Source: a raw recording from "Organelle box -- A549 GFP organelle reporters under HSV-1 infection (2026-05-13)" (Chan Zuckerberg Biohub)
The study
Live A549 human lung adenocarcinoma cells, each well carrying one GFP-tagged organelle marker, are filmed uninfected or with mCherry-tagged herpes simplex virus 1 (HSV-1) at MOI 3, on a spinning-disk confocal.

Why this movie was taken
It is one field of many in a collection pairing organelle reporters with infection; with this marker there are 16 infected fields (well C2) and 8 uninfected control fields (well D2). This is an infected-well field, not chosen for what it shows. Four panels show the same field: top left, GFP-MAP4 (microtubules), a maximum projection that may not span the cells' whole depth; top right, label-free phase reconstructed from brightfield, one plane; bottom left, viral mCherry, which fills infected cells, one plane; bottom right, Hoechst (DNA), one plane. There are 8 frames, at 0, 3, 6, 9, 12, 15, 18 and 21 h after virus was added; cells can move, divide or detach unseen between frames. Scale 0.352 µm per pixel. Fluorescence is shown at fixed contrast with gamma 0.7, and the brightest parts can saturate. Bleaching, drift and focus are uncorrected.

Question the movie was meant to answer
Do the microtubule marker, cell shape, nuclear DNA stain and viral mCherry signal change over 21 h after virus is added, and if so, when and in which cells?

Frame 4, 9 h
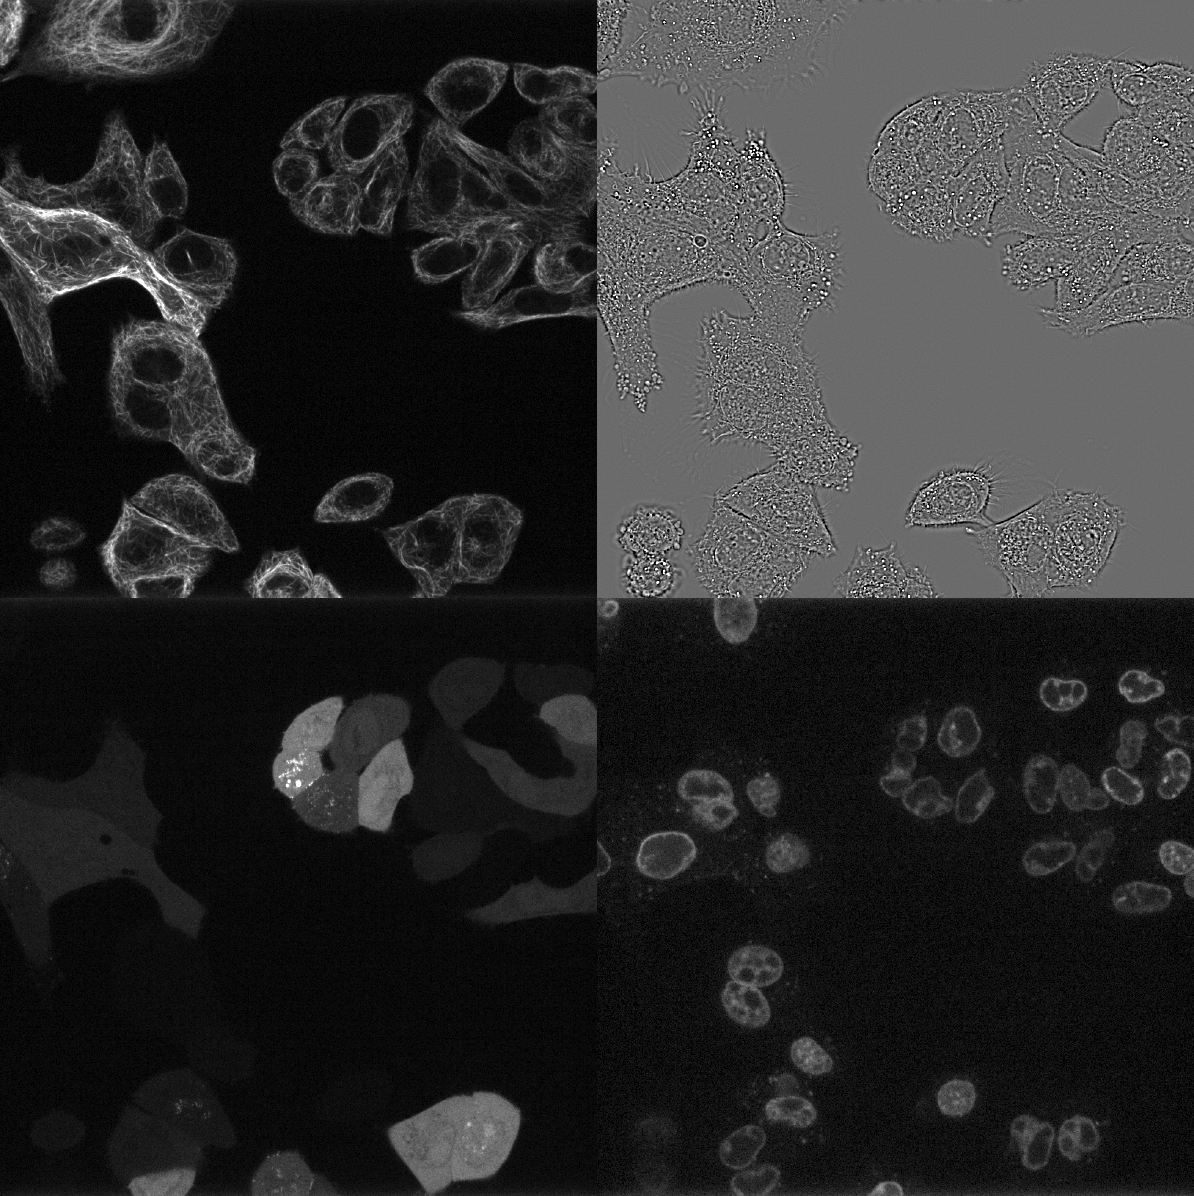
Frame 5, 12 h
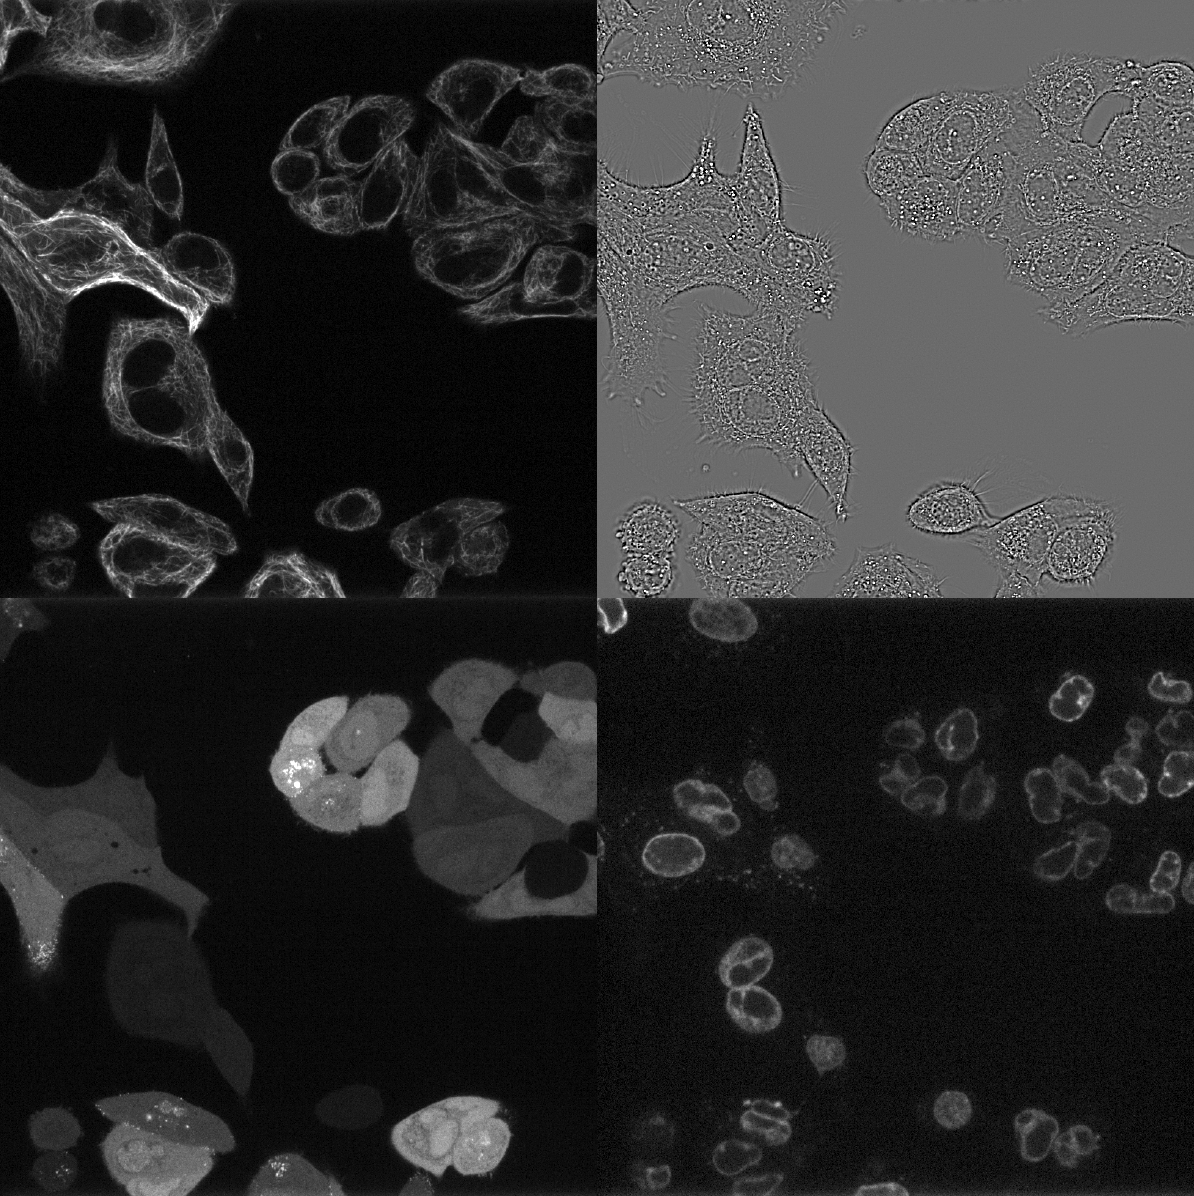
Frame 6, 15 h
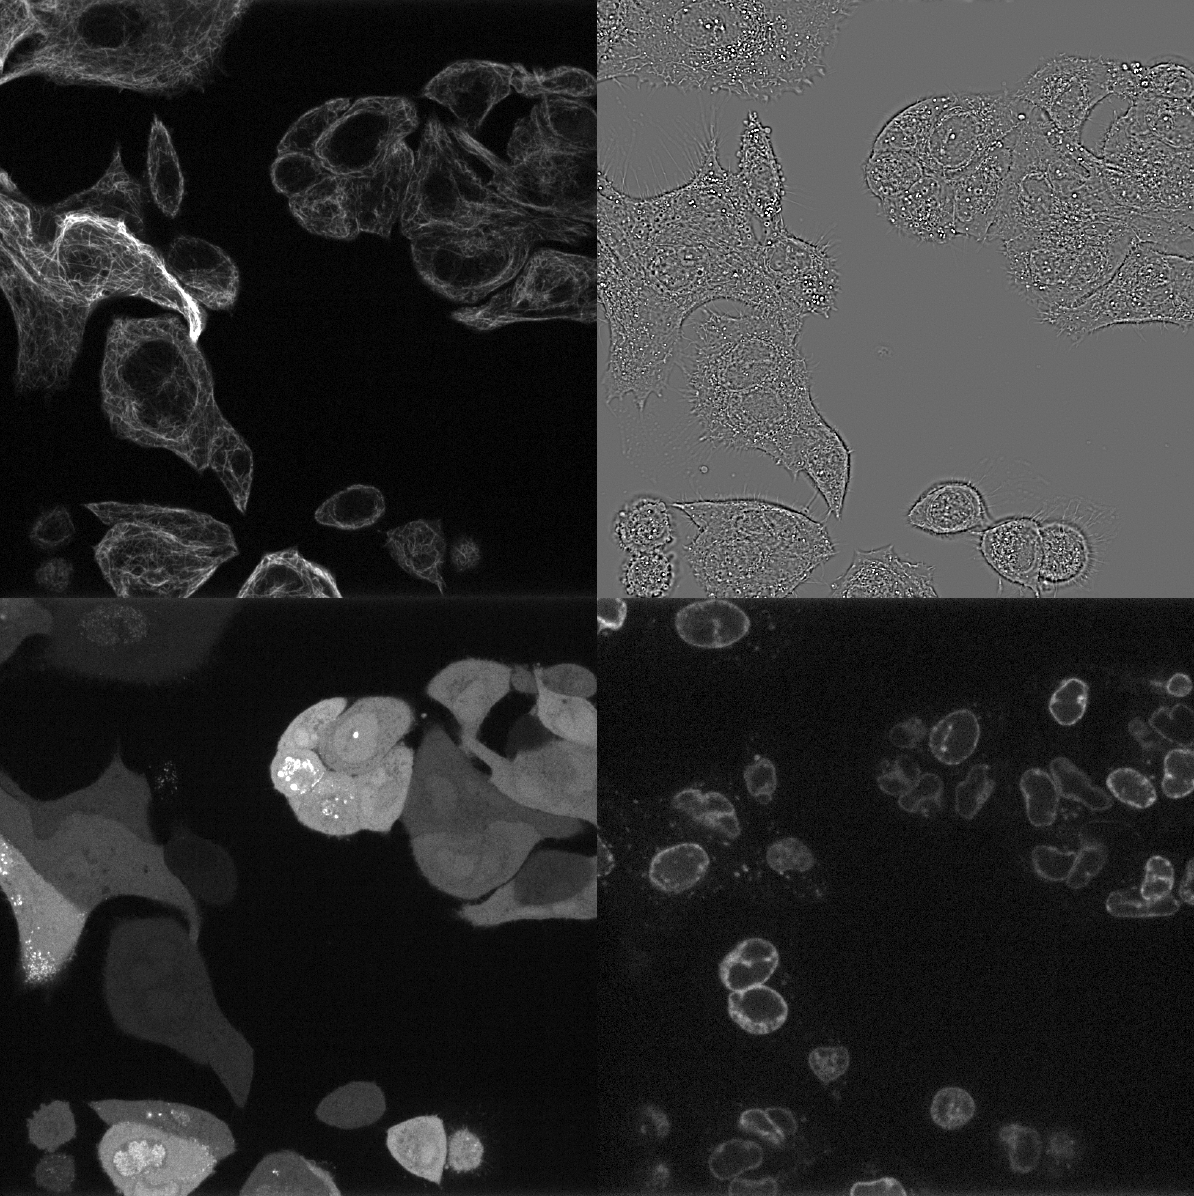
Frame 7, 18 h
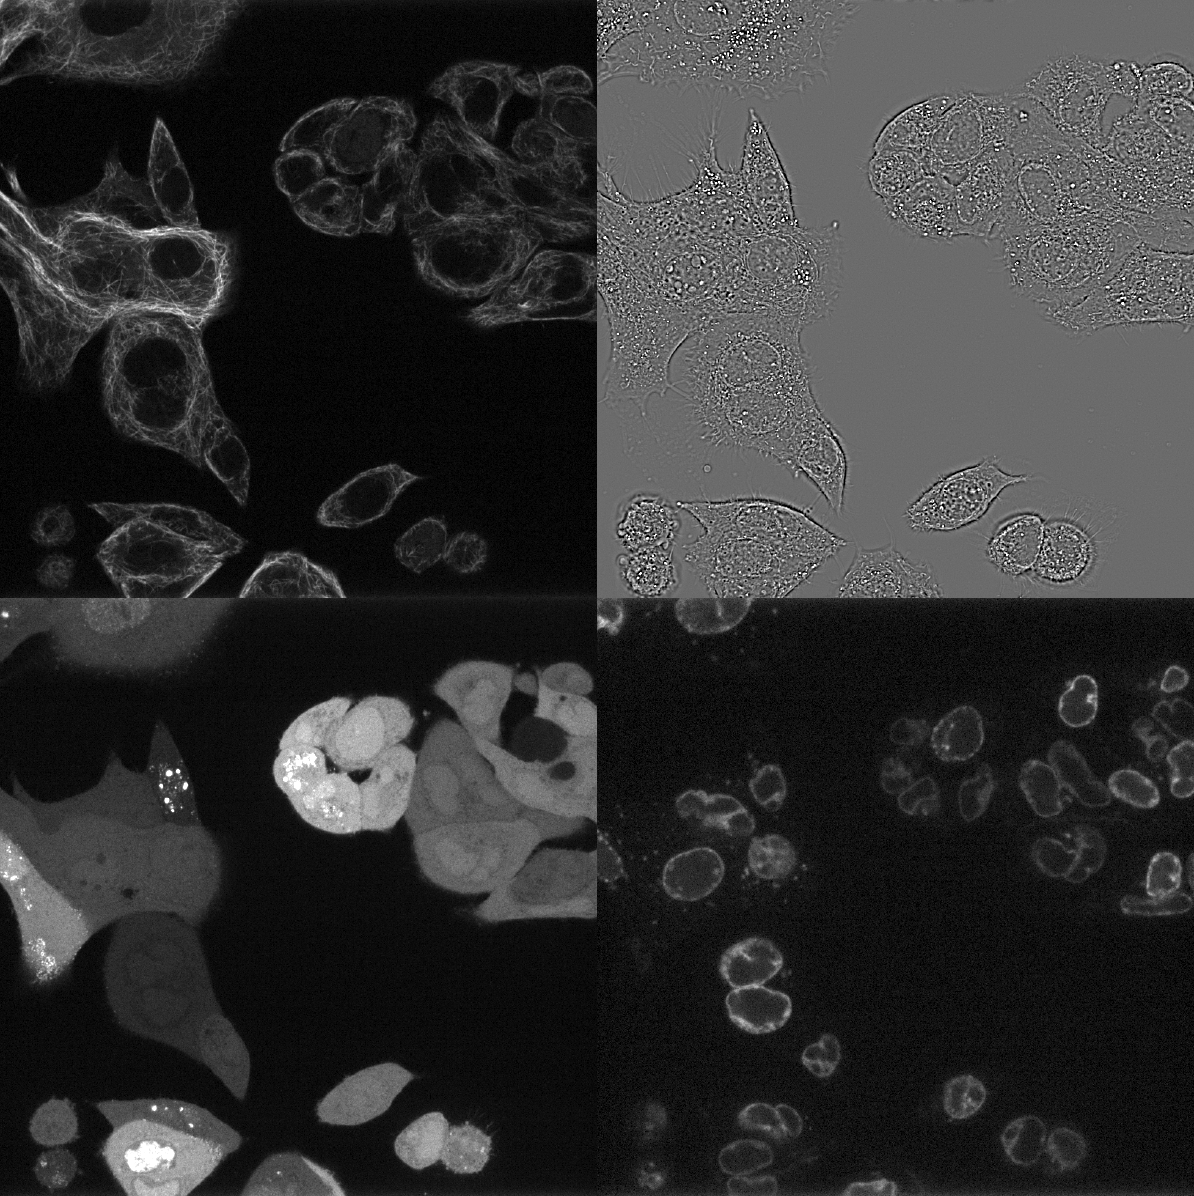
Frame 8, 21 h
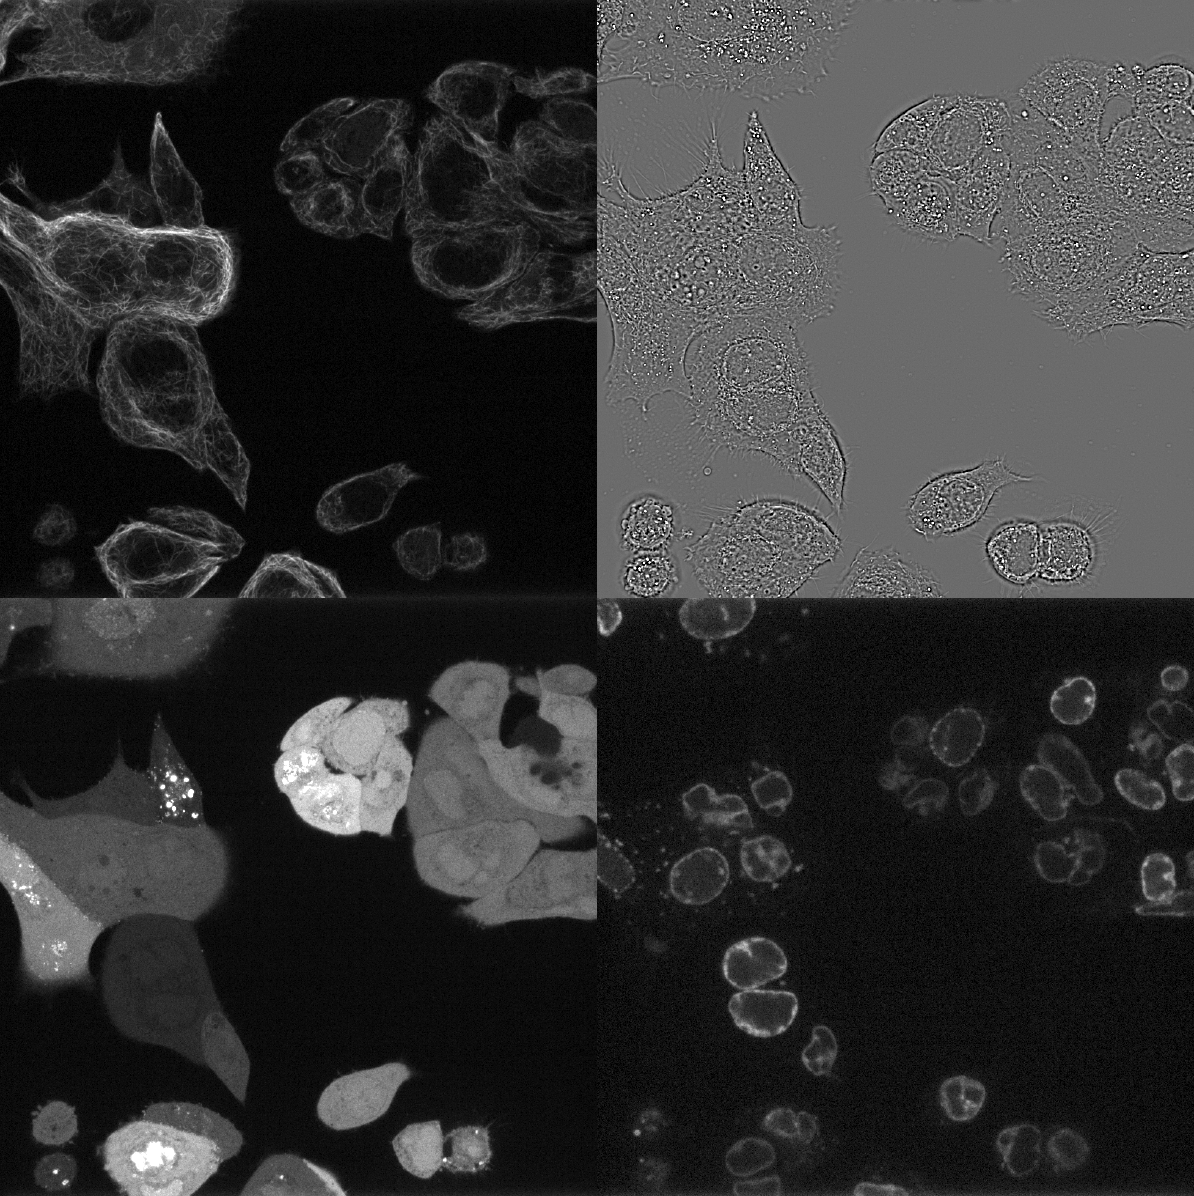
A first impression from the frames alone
Probable fusion, or a cell-in-cell event, with equalised mCherry and shared microtubules. Seen: at 15 h the daughter is much dimmer than its neighbour. At 18 h one mCherry level covers both, the daughter having jumped to match, and bright MAP4 filaments loop around both nuclei; this persists at 21 h. Established: HSV-1 glycoproteins can fuse cells. Inference: fusion best explains the equal level and shared filaments, but overlap or engulfment of the daughter cannot be excluded at 3 h spacing. The daughter-derived nucleus then develops cavities at 21 h, so a late nucleus may receive infection products from its partner.

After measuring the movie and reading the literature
Two herpes-infected cells probably merge into one
Between 15 and 18 hours after herpes virus was added, one small, probably recently divided cell with about a sixth of its neighbour's viral red signal most likely fused with that neighbour, because afterwards red signal, microtubules and outline ran round both nuclei, although the membrane itself was not imaged.

No membrane dye, bleaching or close-interval z-stack exists, so cytoplasmic continuity is inferred, in one pair of cells.

At 15 h a bright-MAP4 infected cell (A) presses against a small round cell (B), probably one of two daughters of a division near 6 h. They are separate: B holds about a sixth of A's mCherry, the step is sharp and a dense microtubule wall lies along the contact. At 18 and 21 h there is one outline, the halves differ by about 8% in mCherry, B's nucleus carries mCherry at nearly A's level, and bundles run round both nuclei. In strips below the nuclei the wall is gone. The nuclei approach from 38 to 24 µm. The observation is confirmed.

Fusion fits best, at 75-80%. Several measurements cut against certainty. Of six pairs picked by eye that became similar in mCherry, two remained two cells, one of them near-equal for four frames; three were judged merged and one is unresolved. A 10-15% mCherry dip with a MAP4 peak persists near the joint cell's upper edge, either a notch beside the upper neighbour or a remaining partition. A MAP4 peak beside B's nucleus is no weaker than the wall of an unfused pair. What separates the focal pair is the combination: loss of the 15 h wall away from the nuclei, no phase seam by eye, one outer bundle and convergence. The MAP4 projection could hide overlap, but the mCherry and Hoechst are single planes, and B's nucleus there carries the signal. Cells enclosed or indented in C_2_14 look different, as sharply bounded dim discs.

Among three other infected movies, one (C_2_13) repeats it, with a stronger merger at 9-12 h and a probable one at 15-18 h. C_2_6 is unresolved and C_2_14 has none. Uninfected fields cannot be tested with mCherry.

The idea that B's nucleus acquires cavities from A is not supported: B was weakly positive at 15 h, and its unfused sister hollowed earlier (Hoechst CV 0.44 at 15 h against 0.42 in B at 21 h).

No paper accompanies the data. The nearest paper opened calls HSV-1 fusion rare without syncytial mutations or drug; another shows strongly and weakly fusing strains; nuclear clustering after live fusion is described for SARS-CoV-2. The strain here is not stated, so how unusual these mergers are cannot be judged. Viral glycoproteins as the cause are untested. What is left as new is a live microtubule view of one probable merger.

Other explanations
1. Two closely apposed cells that reach the same mCherry by their own synthesis (about 15%). For: of 6 pairs picked by eye that became similar, 2 remained two cells (main-movie pair, ratio 0.27 at 6 h then 0.91, 0.97, 1.07, 1.04 at 9-18 h; C_2_14 pair, 49 against about 100 at 9 h, both about 210-240 at 12 h, then 1.62 at 15 h); 3 were judged merged (focal, two in C_2_13), 1 is unresolved (C_2_6). So equality, even over several frames, is not specific. The sister nucleus also rose from 21 to 142 at 15-18 h, puncta included. Against: those two pairs show a boundary in MAP4 or phase and rounded separately; the focal pair shows one outer bundle, no phase seam by eye and convergence.
2. Overlap, A above or below B (about 4%). For: MAP4 is a projection and could hide it. Against: B's nucleus at 18 h is a dark MAP4 hole (28, against 61 in A's nucleus) and carries A-level mCherry in one plane.
3. Engulfment or cell-in-cell (about 2%). For: close contact. Against: surrounded or indented cells in C_2_14 (2 discs) stay sharply bounded and dim for hours (about 100 inside against 500 outside at 15 h).
4. Focus or display (about 1%). No saturation or repeated frames; neighbours keep distinct levels (112 and 68 at 18 h). B's apparent nuclear growth and Hoechst gain may partly be flattening into the plane.

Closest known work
Nearest opened: PMC5962101 (passages): states that cell fusion rarely occurs in HSV-1 infections and that syncytial mutants or salubrinal cause it; fixed ZO-1/DAPI-stained Vero cells; fusion ratio rose with MOI, read by the authors as infected cells preferring to fuse with infected ones. Same: HSV-1 fusion, infected with infected. Differs: fixed cells, drug or mutants, no microtubules.
PMC10675736 (opened in passages): two HSV-1 strains on Vero; one strongly syncytial with nuclei gathering, the other with little fusion. Differs: fixed, MOI 0.01.
PMC11166935 (opened in passages): live label-free SARS-CoV-2 syncytia in U2OS, nuclei clustering as soon as cells begin to fuse. Differs: virus and cell.
PMC6249643 (opened, one passage matched): live holotomography of viral cytopathic effects including HSV; syncytia named only as a general effect there.
PMC13556964 (opened in passages): review of syncytium-forming HSV-1; A549 did not appear in the matched passages.
PMC5750403 (not opened, abstract): most infected cells that divided became non-permissive for HSV-1 gene expression; here both probable daughters became mCherry-positive.
PMC2882321 (not opened, title and opening): ICP0 dismantles microtubules in HSV-infected cells; here filaments remain at 21 h.
Left as new: only the live MAP4 view of one such merger in A549.

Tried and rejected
Equal mCherry as proof of fusion: rejected; 2 of 6 eye-picked equalising pairs stayed separate.
MAP4 peak on the nuclear axis as a test: not discriminating, since perinuclear filaments in the focal pair and the wall in the C_2_14 pair are of similar height. Strips avoiding the nucleus were used instead.
Ring-by-angle MAP4 comparison with C_2_14: failed as a control, because the segmentation there merged both nuclei.
Box ratios for C_2_6 from 12 h and for C_2_13 (first at 15 h, second at 15 and 21 h): not used. They disagree with the profiles or images, and fixed boxes probably fell off the intended cells (for example 100 against 487, where the profile is an even 399-510).
mCherry mass balance: masks reached neighbours and the frame edge, and synthesis continues.
MAP4 conservation: projection and shape change prevent it.
Partner-supplied cavities: not supported by the sister.
Uninfected controls: clustered nuclei occur there too, so multiple nuclei are not specific.

